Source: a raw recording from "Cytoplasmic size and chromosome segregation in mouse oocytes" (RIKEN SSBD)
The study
The authors artificially decrease or enlarge the cytoplasm of mouse oocytes, film controls alongside, and ask whether cytoplasmic size affects the spindle, which has no centrosomes, and chromosome segregation in meiosis I.

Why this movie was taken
It is one of many recordings collected to compare oocytes of different cytoplasmic size. Whether this one is halved, doubled or a control was not recorded, nor was its stage at the first frame. Left panel: confocal fluorescence, a maximum projection of 11 planes 4 µm apart, so depth is lost. The archive names no markers; green (EGFP channel) is probably spindle microtubules and magenta (mCherry channel) probably chromosomes. Right panel: transmitted light, middle plane only. The field is 53 µm wide (0.119 µm per pixel). 200 frames, about 5.03 min apart, 0 to 1000 min; 21 are missing and black. Whole-field jumps are probably the microscope re-centring on the chromosomes. Images are smoothed, gamma 0.8, with fixed contrast per channel; a weak channel can show mostly background. Bleaching is uncorrected. The recording was not selected for what it shows and may be uneventful.

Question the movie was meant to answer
How do the spindle and chromosomes behave over time in this oocyte, for comparison with oocytes of other cytoplasmic sizes?

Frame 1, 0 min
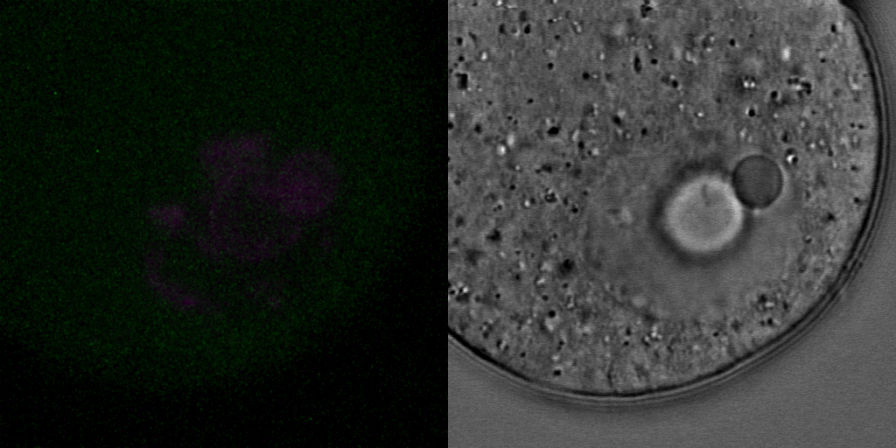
This mouse oocyte is still in prophase I arrest: its nucleus, the germinal vesicle, appears as a smooth, granule-free region roughly 20–27 µm across within granular cytoplasm, off-centre towards the nearby cortex. Inside sits a nucleolus about 9–10 µm wide, touching a smaller sphere that is probably a second nucleolus-like body, given its different contrast. The faint presumed chromosome signal lies around the nucleolus, over the smaller sphere and in scattered patches near the nuclear edge, as expected of bivalents that are not yet fully condensed. The presumed microtubule marker is weak and diffuse through the cytoplasm, with no spindle, perhaps because expression is still low.

In other mouse oocytes, release from arrest activates Cdk1, the nuclear envelope breaks down and the chromosomes condense. Lacking centrosomes, the oocyte builds its spindle from many acentriolar microtubule-organising centres that surround the chromosomes and sort into two poles over hours. The bivalents then align, the spindle moves to the cortex, and anaphase I sends one chromosome set into a small polar body.

The experiment asks whether cytoplasmic volume, which sets how much shared material dilutes or supplies this assembly, alters the spindle and segregation accuracy. This cell's size class cannot be told from the partial view.

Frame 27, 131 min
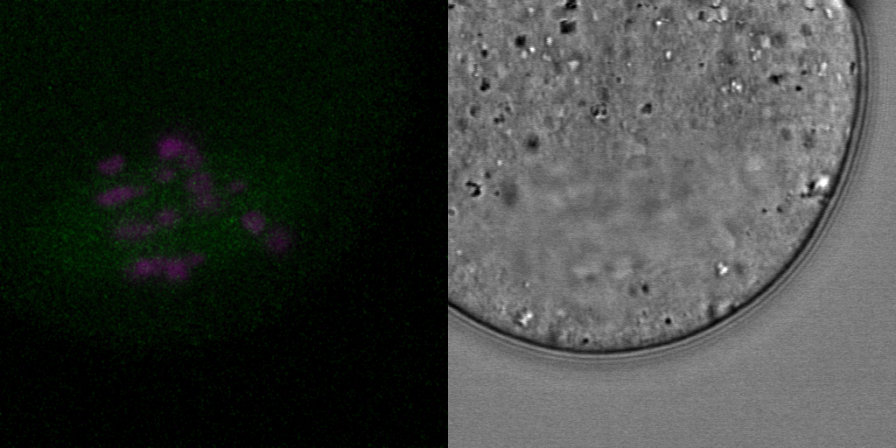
The oocyte has resumed meiosis and is building its first spindle. By 20 min the smooth nucleus and its nucleolus are gone and the presumed chromosomes have gathered into a brighter, compact cluster, so the nuclear envelope has broken down, presumably through Cdk1 activation. By 45–65 min, weak presumed microtubule signal lies among the chromosomes, which resolve into separate bodies, many around its periphery. This resembles the early ball-and-belt arrangement known from other mouse oocytes, where microtubules push chromosomes outward.

By 111 min the chromosome array has widened from roughly 16 to 25 µm. Many bodies are elongated along the long axis of a diffuse, oval microtubule region, suggesting that the spindle is becoming bipolar and may be stretching bivalents. A granule-poor zone around it indicates that large organelles are excluded.

At 131 min the chromosomes remain scattered with no metaphase plate: this is prometaphase I. The poles are not resolved, so bipolarity and kinetochore attachment remain uncertain.

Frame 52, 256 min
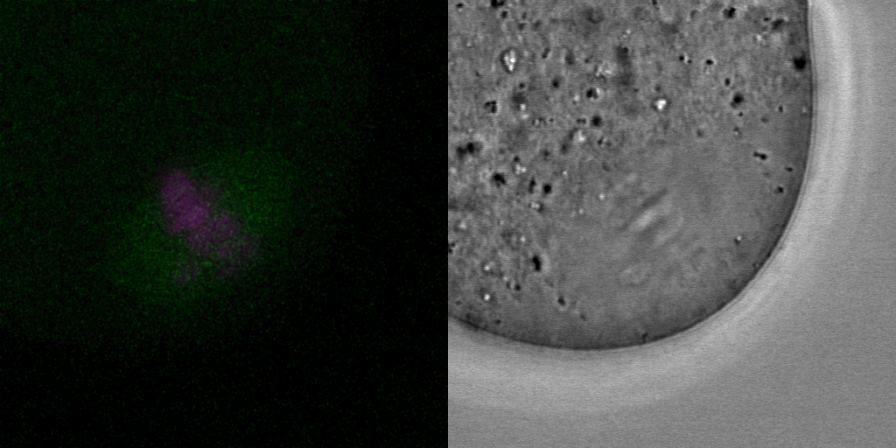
The oocyte has gathered its scattered chromosomes into a metaphase-like plate on a bipolar spindle. At 151 min the presumed bivalents are still spread out, several of them stretched along the spindle axis. They look narrower at 171 min, then form an open ring with a central gap at 191 min, so congression is not steadily one-way, although a turn of the spindle could contribute. Between 191 and 236 min they tighten into a band, by 256 min about 16 µm long and 5–7 µm thick.

Presumed microtubule signal now flanks this band on both sides, which strengthens the earlier bipolar reading. Fine striations in transmitted light run along the spindle axis, probably bivalents pulled towards opposite poles. The axis turns by roughly 25–30° between 236 and 256 min, by spindle rotation or rolling of the whole oocyte.

The spindle lies roughly parallel to the nearest cortex. The centre of its chromosomes is now about 13 µm from that membrane, against about 17 µm at 131 min, which may be a slow approach of the spindle, although tilt or a change of focal plane could do the same. Granules have thinned there too. The plate is uneven, so full alignment is unproven, and anaphase has not begun.

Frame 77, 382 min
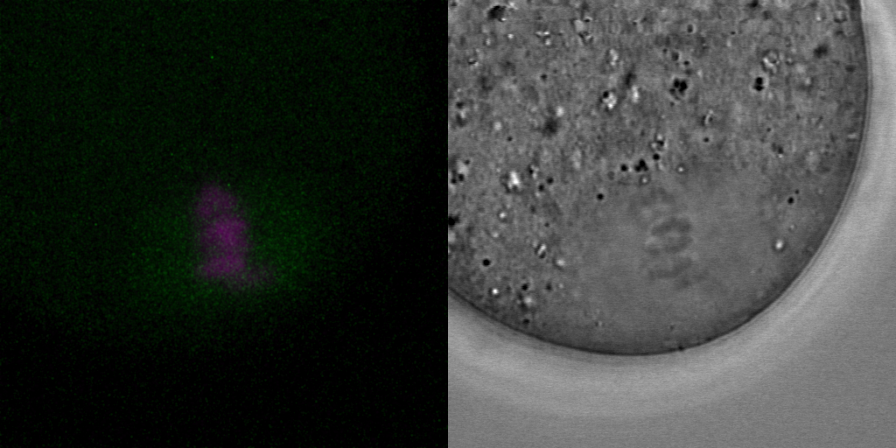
The oocyte is holding its bivalents at a metaphase I plate rather than separating them. In other mouse oocytes the spindle checkpoint and slowly maturing kinetochore–microtubule attachments delay APC/C activation, the trigger for separase, for hours; that is probably the wait here, though neither is visible.

Alignment is not perfect. One end of the plate stays ragged, with chromosomes projecting along the spindle axis at 342 min and a faint tail still there at 382 min, possibly bivalents still correcting their attachments. The main band has shortened from about 16 to 12–13 µm, through tighter packing or tilt in the projection. In transmitted light, elongated, partly looped bodies lie side by side along the spindle axis, which fits bivalents under tension from opposite poles.

The axis wavers, then turns about 25° between 362 and 382 min, leaving it more oblique to the nearest cortex. Cell rolling could do this too. The centre of the plate stays about 12–14 µm from the membrane throughout, so no further approach to the cortex is evident.

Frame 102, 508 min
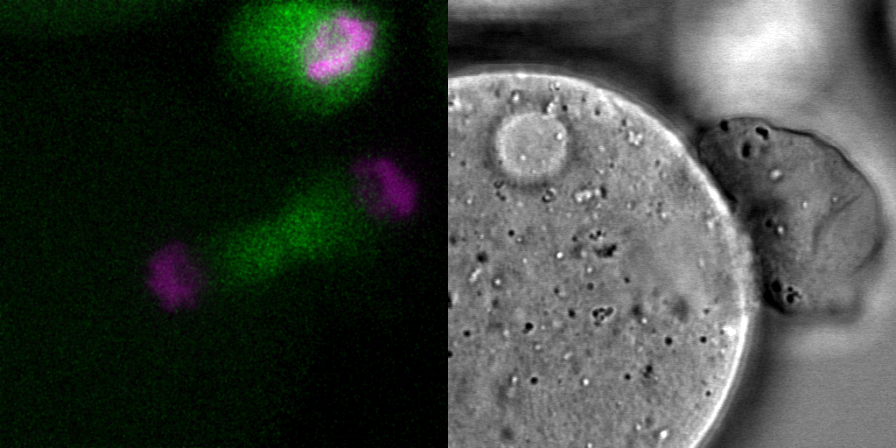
Checkpoint restraint has ended and the oocyte is dividing: it held one metaphase-like chromosome band through 482 min, entered anaphase I by 487 min, just under 8 h after nuclear breakdown, and was pushing out its first polar body by 497 min. Probably APC/C activated separase, cutting arm cohesin so that homologous chromosomes could part. The spindle axis swung by roughly 25–35° between 472 and 482 min, just before separation, and by then the centre of the plate lay about 11 µm from the nearest membrane, 2 µm closer than at 382 min.

The two parallel sets lie about 7 µm apart at 487 min, about 25 µm apart by 497 min and about 28 µm apart at 508 min, with the outer set over a protruding body at the cortex. In other mouse oocytes, loss of Cdk1 activity at anaphase onset switches on actin assembly that drives the spindle into the cortex and makes it protrude [PMC6168559]; a protrusion appearing within 10 min of separation fits that, though actin is not labelled here. Presumed microtubules brighten between the sets, as expected of a central spindle, and narrow midway by 508 min. No lagging chromatin is evident, although faint pieces could be missed.

The much brighter chromatin-containing body that enters view at 508 min is a neighbouring cell, perhaps another oocyte's polar body.

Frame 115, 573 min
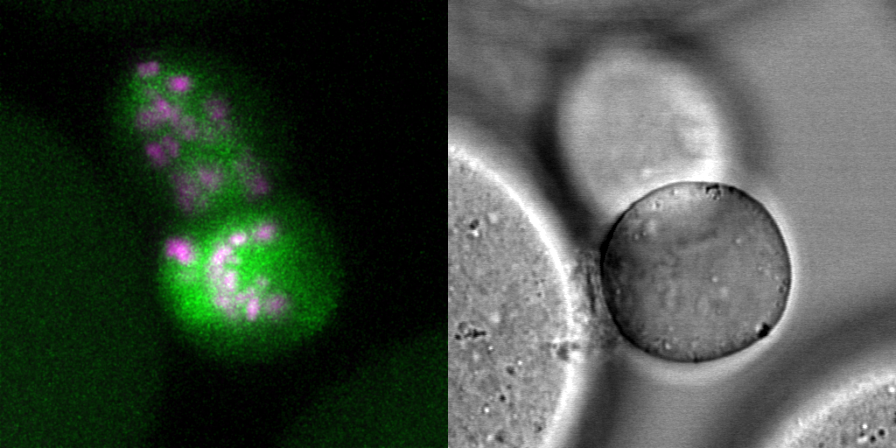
The dividing oocyte is finishing its first division as it passes out of view, and the cells that follow are its neighbours. At 513 min its chromosome sets lie about 30 µm apart, and the presumed microtubules between them are pinched into two unequal halves, as expected when a cleavage furrow squeezes the central spindle. By 518 min only the outer set remains at the edge of the view, so completion of the polar body is not seen.

A neighbouring oocyte already carries a bipolar spindle. Presumed microtubules extend over about 17 µm at 518 min and 20 µm from 528 min, while its chromosomes draw into an uneven central band by 553 min. The small cell touching it, probably its first polar body, suggests that this is meiosis II, although its first division was not filmed. In other oocytes, Cdk1 rises again after anaphase I without an interphase, so chromosomes stay condensed.

The small cell stays in an M-phase-like state too. Its chromosomes loosen from a ring at 518 min into separate bodies by 528 min, then lie in uneven clumps along a bent microtubule array that stretches to about 22–26 µm at 533–558 min. They do not form two matched sets, so this is not convincing anaphase; an array turning to side view, or lengthening, would explain it. By 573 min the cell is rounder, about 22 µm across, its chromosomes in an arc with one outlier.

A second small chromatin-containing cell appears from 558 min as the view shifts towards it, so it was probably already there.

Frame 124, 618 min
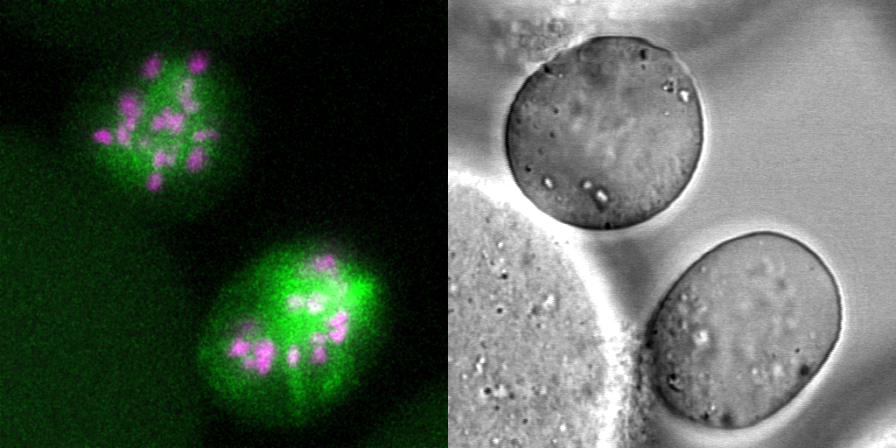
The lower small cell, probably a polar body, is reorganising its microtubules without aligning its chromosomes. The presumed microtubule marker is broad through 588 min, begins to concentrate towards one side at 593–603 min, and by 613–618 min forms a bright focus at the cortex, with faint fibres on the far side of the chromosomes. This suggests that microtubules are being gathered into a dominant pole, although rolling could have brought an existing one into view. The cell also lengthens, from about 22 µm round to roughly 25 by 21 µm, with the focus near one end, so microtubules may be pushing on its cortex.

Its chromosomes separate into uneven groups rather than two matched sets, so this is not convincing anaphase. The other small cell keeps condensed, scattered chromosomes in weaker microtubule signal. It moves freely with no visible bridge, so it is probably a separate polar body rather than a product of cleavage here.

The neighbouring oocyte's chromosomes are no longer in view, so its meiosis cannot be followed here.

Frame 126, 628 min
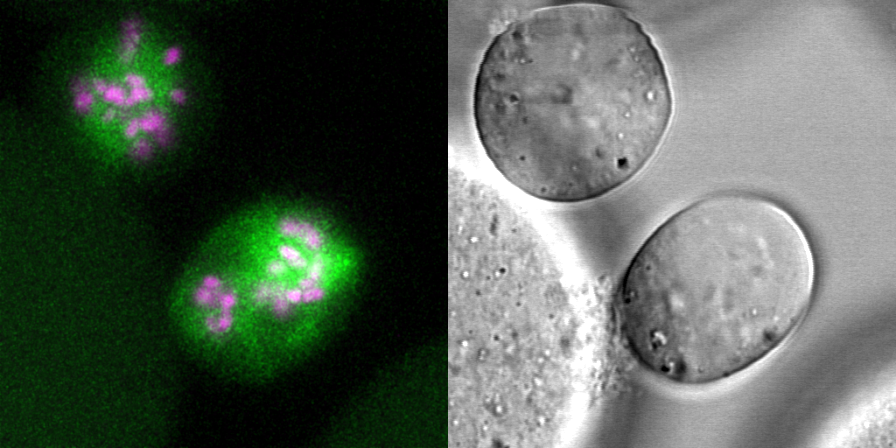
The lower small cell, probably a polar body, is sorting its chromosomes into two unequal groups around a lopsided microtubule array. At 618 min, single bodies still linked the two groups. By 628 min these appear to have joined the larger set, which curves around the bright cortical focus, leaving about five bodies clustered in much weaker microtubule signal. Chromosomes drawn towards one dominant pole would explain this. The group centres stay roughly 10 µm apart, so the clearing between them comes mainly from local regrouping. The uneven numbers and lack of steady separation still argue against normal anaphase.

The faint fibres on the far side persist at 623 min but are lost by 628 min, while the focus remains. Microtubules there may have disassembled, though a turn of the cell could hide them.

The other small cell's chromosomes shuffle from a spread array into a looser central cluster with outliers. They stay condensed and unaligned, and its shifting granules suggest that rolling contributes.

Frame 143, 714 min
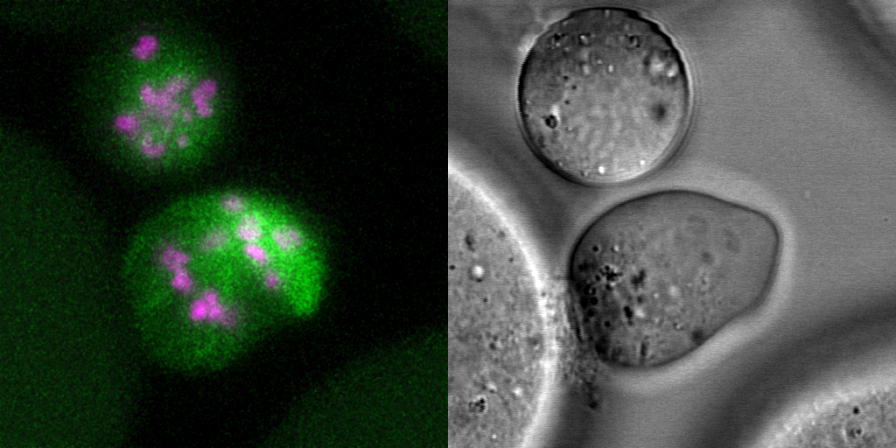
The upper small cell turns out to have an organised spindle, so the earlier reading of purely scattered, unaligned chromosomes was probably too strong. At 643 min the cell is oval, with presumed microtubules on both sides of a central chromosome band and single chromosomes stranded near each end. From 658 to 698 min it looks rounder and narrower, its chromosomes forming a radiating rosette that is also faintly visible in transmitted light. Turning the spindle towards end-on view would explain both changes, though some disorganisation is possible. By 714 min an outlier reappears, and there is no anaphase.

The lower cell's array remains one-sided, but several chromosomes leave the microtubule-rich group at 648–653 min and end up near the weaker group, leaving more even clusters. This reversible traffic suggests unstable attachments rather than segregation. Its cortical focus spreads into a broad cap while that end bulges, and the flank beside the cap is indented in the mid-plane at 678 and again at 698 min, then flattens. Microtubule pushing or cortical contraction may be responsible; no cleavage follows so far.

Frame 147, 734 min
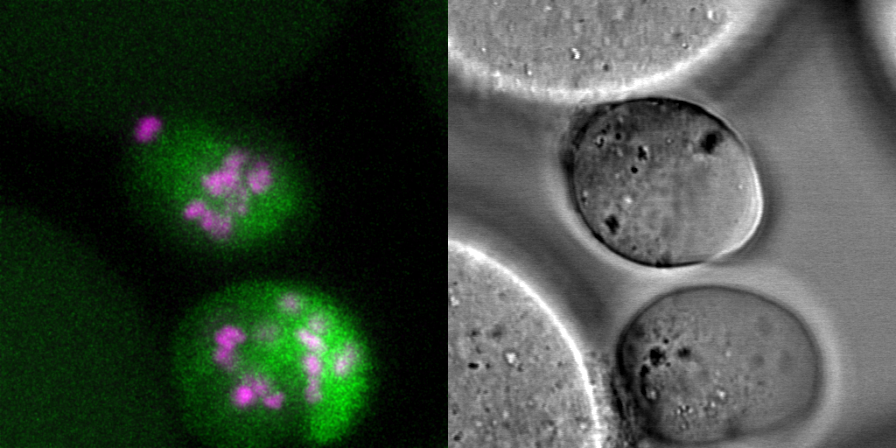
The upper small cell has turned its spindle back to a side view, which supports the earlier end-on explanation for the rosette. Between 714 and 734 min its chromosomes come to lie as a loose band across the cell's long axis, with presumed microtubules on both sides. The outlier, projected about 7 µm from the main group at 714 min, is now about 12 µm away at one end of the cell, as a tilting spindle would produce. It probably has not aligned, perhaps for want of attachment to both poles. The cell lengthens from about 20 µm round to roughly 23 by 19 µm, so part of this may be pole pressure on the cortex, or contact with the neighbouring oocyte.

The lower cell keeps its two chromosome groups about 9–10 µm apart, so this is still not anaphase. Its indented flank, bordering the microtubule-rich cap, persists until 729 min, and the visible outline is smoother by 734 min. That suggests reversible cortical contraction rather than a furrow completing cleavage, although rotation could hide it.

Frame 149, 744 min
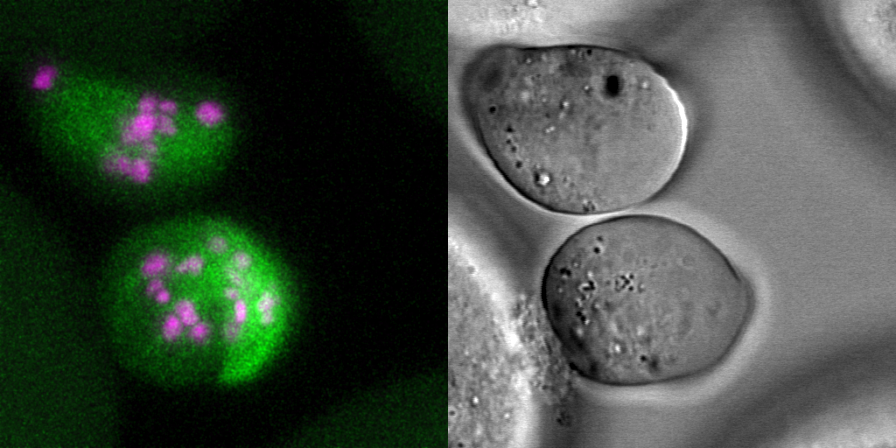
The upper small cell is bulging where a stray chromosome meets its cortex. Its outline is smooth and nearly round at 739 min, but by 744 min a lobe about 5 µm wide has pushed out over that chromosome, and the cell reaches roughly 27 µm long. In mouse oocytes, chromatin near the membrane remodels cortical actomyosin through Ran-GTP, which may explain a bulge here; pole pressure or rolling could contribute. Several chromosomes trail towards the opposite end at 739 min, and one stands about 8 µm from the central band by 744 min. With single chromosomes now at both ends, as at 643 min, the spindle probably still has unattached or one-sided attachments. The band itself has not split, so this is not anaphase.

The lower cell keeps its one-sided microtubule cap, with a sharp inner edge reaching the cortex. Chromosomes remain between its two groups, which are about 8 µm apart, so segregation is not progressing. Its capped end becomes slightly pointed by 744 min, without a furrow.

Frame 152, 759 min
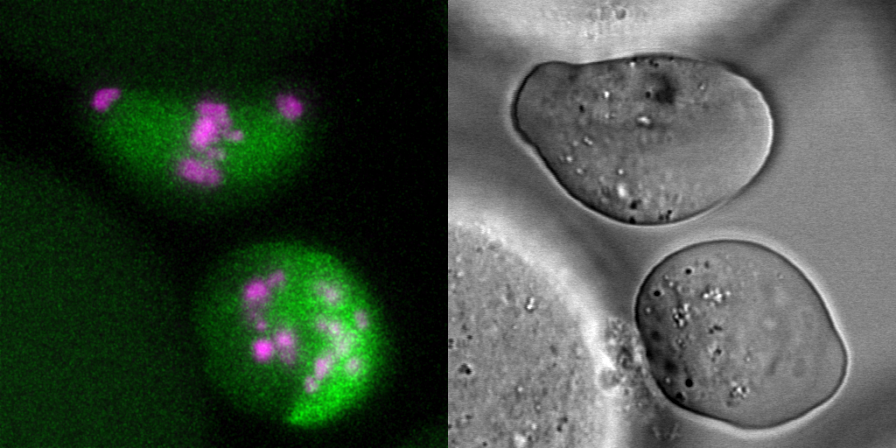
The upper small cell keeps a bipolar spindle under strain, with unaligned chromosomes at both ends. Its central chromosomes form a tighter band across the long axis, with presumed microtubules on both sides, by 759 min. The stray bodies lie about 12 and 10–11 µm from it, with no splitting of the band. The second stray is farther out than before, which suggests poleward movement or one-sided attachment, though a more side-on spindle would look similar.

The cell lengthens to about 30 µm while staying roughly 20 µm wide. The bulge over the first stray is now a distinct shoulder, while a blister-like protrusion beyond the other stray at 749 min is gone by 759 min. Weak or unevenly contracting cortex near chromatin probably contributes, as may pole pressure or squeezing by neighbouring oocytes.

The lower cell retains its microtubule cap. Its chromosomes form two clearer arcs, still about 8–9 µm apart, so local regrouping or turning is likelier than anaphase. Its pointed end rounds off by 749 min, without a furrow.

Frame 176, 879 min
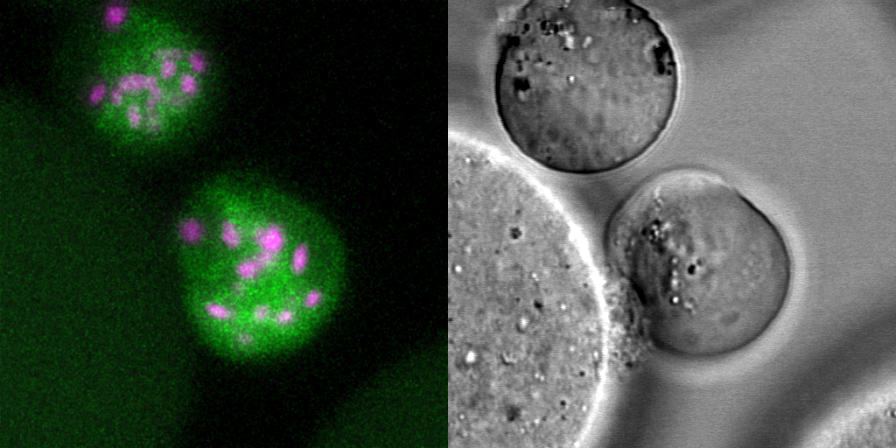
Both small cells remain in an M-phase-like state, with condensed chromosomes and no convincing anaphase. The upper cell keeps a chromosome band and two strays through 819 min, while a blister-like protrusion returns at the cortex beyond one stray at 774 and 809–814 min and subsides each time, as expected of weak or unevenly contracting cortex. The band then loosens, spreading by 879 min into a rosette with an outlier about 10 µm away, and the cell shortens from about 30 µm to a nearly round 21 µm. Another turn towards end-on view would explain both, and different granules come into focus from 859 min, although partial loss of alignment cannot be excluded.

The lower cell's microtubule cap persists through 859–869 min and loses its sharp edge by 879 min, when signal is broader and partly lies between the chromosome groups. The array may be redistributing towards a less one-sided form, but rolling could hide the cap. Its chromosomes become more separate, with one isolated near the cortex; the groups stay about 8–10 µm apart. The flank facing the large oocyte indents between them at 839–869 min, suggesting contraction or contact. From 874 min a second, blurred contour shows behind the granule-rich end, so the cell is probably tipping out of the mid-plane and the indentation may be hidden rather than gone.

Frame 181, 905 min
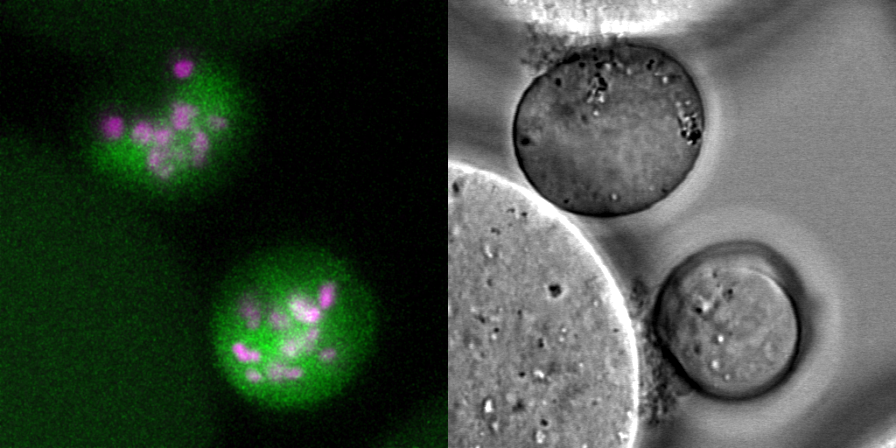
Both small cells stay M-phase-like, with condensed chromosomes and no anaphase. The upper cell's rosette gives way by 899–905 min to a loose cluster with presumed microtubules concentrated on two opposite sides, and two strays lie about 7–9 µm from the cluster centre. A spindle turning partly back towards side view fits this, so the rosette probably did not mean lasting loss of organisation. The strays probably still lack stable attachment to both poles.

The lower cell looks rounder, but it is probably tipping towards an end-on view rather than relaxing. A blurred crescent stays behind its granule-rich end at 884–899 min, a broader out-of-focus contour surrounds the smaller mid-plane profile by 905 min, and its fluorescent area falls by about a fifth without any cleavage. Its chromosome arcs blur as bodies overlap in the gap between them, and by 905 min presumed microtubules are brightest among the chromosomes instead of at the cortex. The array may have become more central, although a one-sided array seen along its axis could look the same. The abrupt rearrangement between 899 and 905 min is therefore probably rolling in large part, and gives no sign of progressive segregation.

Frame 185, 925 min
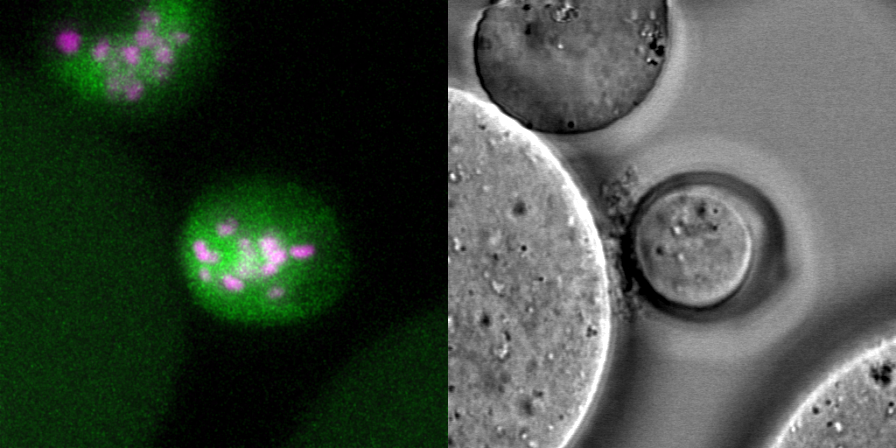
Neither small cell is segregating its chromosomes; both remain M-phase-like, and the lower one is still reshuffling. After another rearrangement by 910 min, its chromosomes hold a similar layout until 915 min, then several draw into a tight cluster by 925 min. One elongated body points outward from it, and a looser arc stays about 8 µm away on the side facing the large oocyte. Presumed microtubules are brightest between and among these chromosomes and weak in the far half of the cell, so the array is chromosome-centred but again off-centre in the cell. Local bundling or poleward pulling could gather chromosomes this way; unchanged group spacing argues against anaphase.

The cell has not obviously shrunk: its sharp mid-plane outline falls from about 17 to 14 µm, but a larger blurred contour reaches beyond it on one side and the fluorescent profile stays about 20 µm long. A lobed cell seen nearly end-on, with one lobe in focus and another above or below it, fits best, so some of the regrouping may be rolling.

The upper cell's side stray nears the cluster at 910 min, then lies about 4 µm away again, so it has not congressed stably.

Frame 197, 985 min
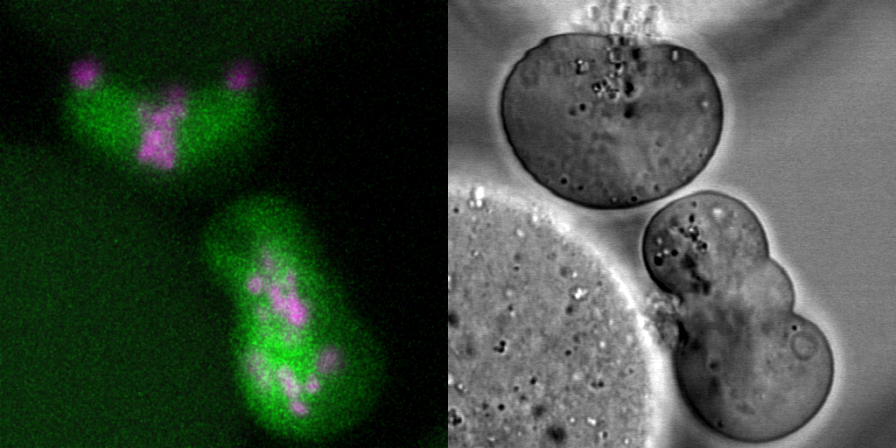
The lower small cell is deeply lobed, and its chromosomes lie across its waist. As it tips back from an end-on to a side view, the second lobe comes into focus from 935 min, and by 965 min the cell is about 31 µm long, with end lobes roughly 15 and 18–19 µm wide and a smaller bulge between them. Its fluorescent area returns to about 290 µm², as before it tipped, so the small profile of the preceding hour was probably a matter of viewing angle. The constriction may have deepened while hidden, perhaps from the indentation seen between the chromosome groups at 839–869 min, but continuous microtubule signal and chromosomes near the neck suggest cleavage is incomplete. The groups remain about 10 µm apart, and the granule-rich far end lacks obvious chromatin, so cortical contraction appears poorly matched to chromosome segregation.

The upper cell's chromosomes tighten into a band by 955–965 min, with microtubules on both sides and one stray about 12 µm away towards each end. Returning to side view probably contributes. The spindle looks arched, perhaps bent by confinement, and the unsplit band still indicates no anaphase at 985 min.

